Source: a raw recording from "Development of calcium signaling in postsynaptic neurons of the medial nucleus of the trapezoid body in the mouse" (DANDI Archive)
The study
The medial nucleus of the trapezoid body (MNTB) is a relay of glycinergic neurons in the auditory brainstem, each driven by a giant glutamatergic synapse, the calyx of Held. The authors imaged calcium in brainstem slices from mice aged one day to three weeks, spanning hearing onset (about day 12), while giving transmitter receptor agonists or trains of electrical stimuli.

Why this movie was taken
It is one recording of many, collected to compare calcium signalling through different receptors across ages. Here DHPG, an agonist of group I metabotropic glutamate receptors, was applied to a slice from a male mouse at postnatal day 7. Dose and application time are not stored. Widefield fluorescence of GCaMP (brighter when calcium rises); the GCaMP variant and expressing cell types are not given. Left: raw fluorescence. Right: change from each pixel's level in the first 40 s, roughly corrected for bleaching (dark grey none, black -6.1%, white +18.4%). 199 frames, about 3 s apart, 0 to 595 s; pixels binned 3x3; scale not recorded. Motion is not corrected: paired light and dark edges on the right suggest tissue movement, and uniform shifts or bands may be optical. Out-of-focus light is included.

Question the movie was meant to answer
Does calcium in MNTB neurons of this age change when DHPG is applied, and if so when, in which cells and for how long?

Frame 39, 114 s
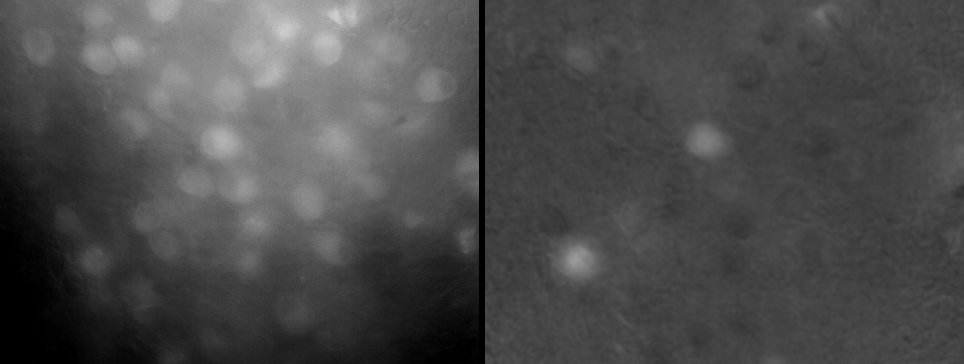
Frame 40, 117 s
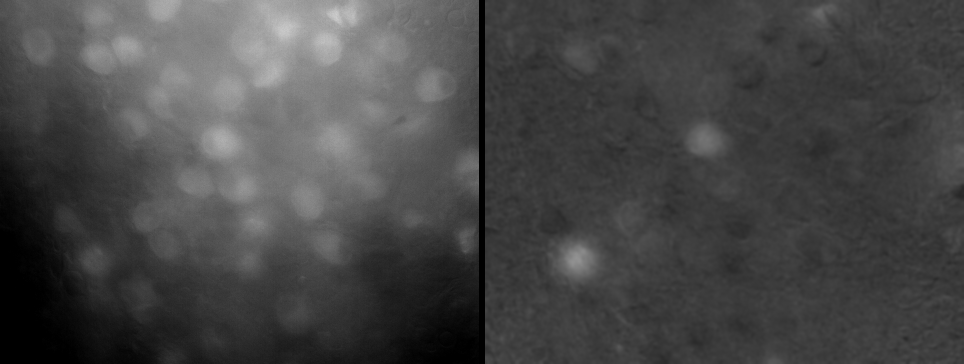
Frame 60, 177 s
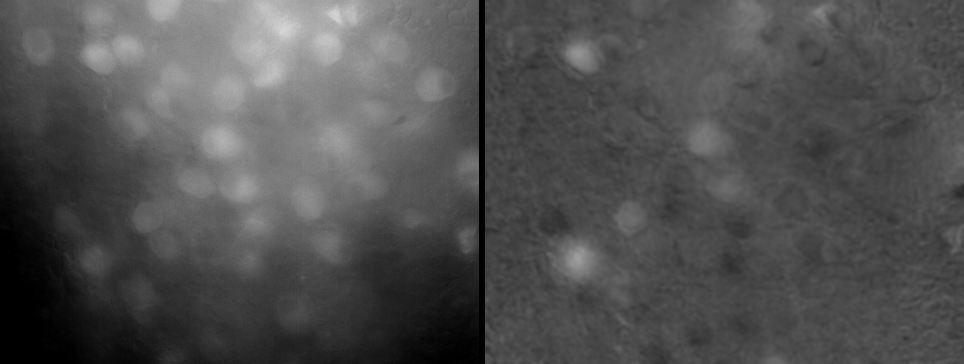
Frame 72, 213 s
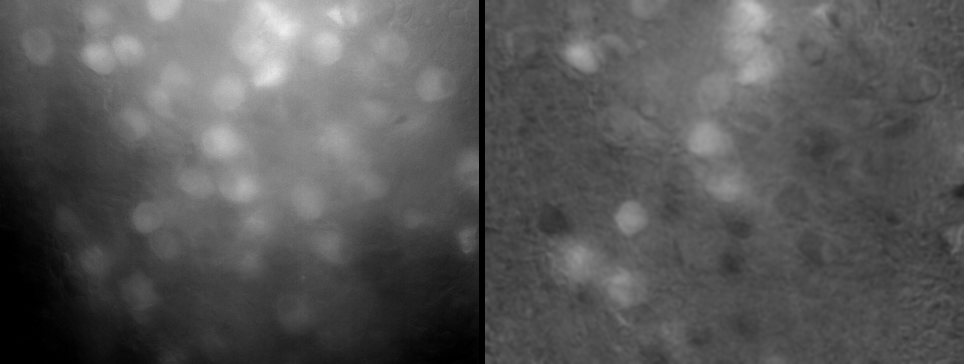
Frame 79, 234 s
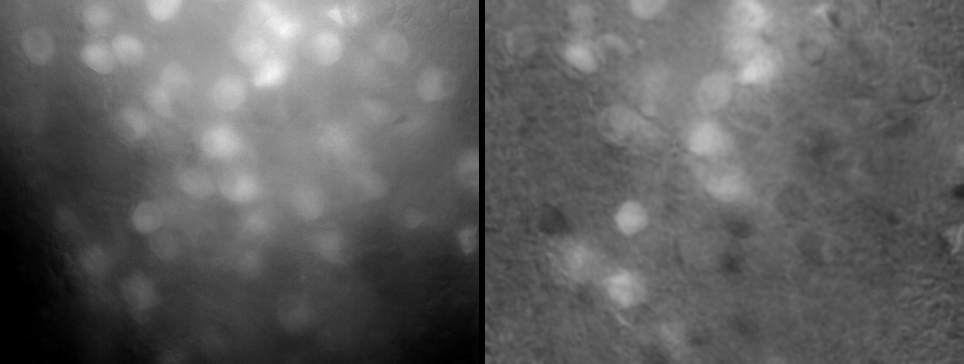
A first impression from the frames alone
Neighbouring somata respond minutes apart, with a late bias to the right and no travelling front. Frames: two somata rise at about 96-108 s, most others at about 190-310 s, and right-margin cells at about 320-350 s. Several late cells also brighten in the raw fluorescence. Onsets stay scattered, and unresponsive cells sit between responders. Notes: AMPA recruited 16 somata in a slice from the same mouse within about 12 s. Inference: slow perfusion alone should not separate adjacent cells by minutes, so cell-specific mGluR coupling, store filling or threshold may set the delay, with an access gradient on top. Delay could be a marker of how mature each neuron is before hearing onset.

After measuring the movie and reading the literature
Neighbouring auditory neurons answer DHPG minutes apart
In one brain slice from a week-old mouse, 34 auditory neurons gave similar slow calcium rises at times spread over about four minutes, and half of the closest pairs differed by about a minute or more, whereas a different drug made 12 cells from the same animal respond within about 15 seconds; what sets each cell's delay was not tested.

What is missing comes first: this is one slice, none of the four other DHPG movies clearly repeats it, and there is no tracer, repeat, vehicle or stored drug time. The timing pattern is seen; its cause is not.

In this P7 slice 34 of 36 soma ROIs give a calcium rise above 2% of F, after gamma inversion, motion correction and haze subtraction. Half-rise times run from 105 to 367 s, SD 65 s. Two cells step up together at about 96-108 s, most follow at 190-320 s, and the last come at 325-367 s, on the right but also low in the centre. Of 16 close pairs, 8 differ by more than 60 s and 5 by 30 s or less; without haze subtraction the counts are 7 and 7. The movie is raw widefield frames with binning, not a projection, so averaging over time cannot create the order, and unsubtracted traces keep it (rho 0.96). Out-of-focus light can change the size of individual gaps.

Position matters more than 'no front' suggests: a plane explains 30% of variance (p 0.004), 39% without the two early cells, and near pairs are slightly more alike than chance. Most variance is local. Cells mostly replay a similar transient at different times: aligned on half-rise they match the mean of the rest at median r 0.96, against 0.74 unaligned, and peak follows onset with slope 0.94.

The strongest contrast is AMPA in the same animal. With the same hand-ROI method 12 of 17 ROIs rise within 171-186 s, SD 4.0 s, and 0 of 5 close pairs differ by more than 6 s. It was another slice and field, at a stronger relative dose. The 0.5 mL chamber at 2-3 mL/min should exchange in about 15 s. Depth alone is unlikely, since sharp somata span 153-358 s.

I favour a cell-specific delay or threshold plus an access gradient (about 55%); intrinsic delay and thresholds on a slow ramp cannot be separated. The two early cells may be spontaneous. Whether late cells start after washout cannot be said: 8, 2 or 0 of 34, for arrival at 96, 150 or 190 s. Store filling and maturity are untested.

The source paper, in the passages read, reports averaged amplitude and area; Fig. 3A plots individual traces by its caption. Uneven onset under a common agonist is known elsewhere (PMC4387530; PMC12839610), and isolated hippocampal neurons answer DHPG rapidly (PMC3197673). What is left as new is a measured onset spread in one MNTB slice.

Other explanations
1. A slow DHPG ramp from flow or dead space meeting different thresholds. For: rightward gradient, slow responses, AMPA may saturate too soon to reveal a ramp, flow in this run unrecorded. Against: known chamber exchange time. It still needs cells to differ. About 25%; not separable from intrinsic delay here.
2. Depth or diffusion alone. Against: sharpness rho 0.05, the 12 sharpest somata span 153-358 s. Sharpness is only a proxy for depth. About 7%.
3. Spontaneous, network or injury events not caused by DHPG. For: no vehicle; o and j step early, j has an odd shape (r 0.65), tissue drifts and blurs. Against: 34 of 36 ROIs respond once in one window. About 10% overall, about 40% for o and j.
4. Imaging or processing artefact. Against: unsubtracted traces keep the spread and order (SD 62 s, rho 0.96); ROI and annulus choices do not matter. For: the size of neighbour gaps partly depends on haze subtraction. About 3%.

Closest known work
Nearest: PMC13679670 (opened, passages): same data and drug, averaged amplitude and area. Left as new: the measured onset spread among 34 ROIs in this slice and its size between neighbours.
PMC4387530 (opened, passages): cultured urothelial cells given ATP show immediate and delayed or absent calcium responses. Same: uneven onset to a common agonist. Differs: epithelium, another receptor; time scale not compared.
PMC12839610 (opened, passages): hippocampal neurons respond non-simultaneously to domoic acid, glutamate and KCl, delays about 30-80 s, attributed to early GABA release. Differs: ionotropic agonists, mixed cell classes.
PMC3197673 (opened, passages): dissociated CA1 neurons respond rapidly to 50 uM DHPG with amplitude variable between cells but consistent within a cell. Same: drug, cell-specific response. Differs: amplitude not latency; its fast rise speaks against minutes being inherent to DHPG signalling.

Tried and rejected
Single smooth plane as full account (R2 0.30-0.39). Depth proxy, contrast and amplitude as predictors (none). ROI or haze artefact for the order. Common end time (peak follows onset). Response after washout (depends wholly on assumed arrival). Onset SDs of the other DHPG movies as replication: not used, since many detections are motion edges or weak drifts.

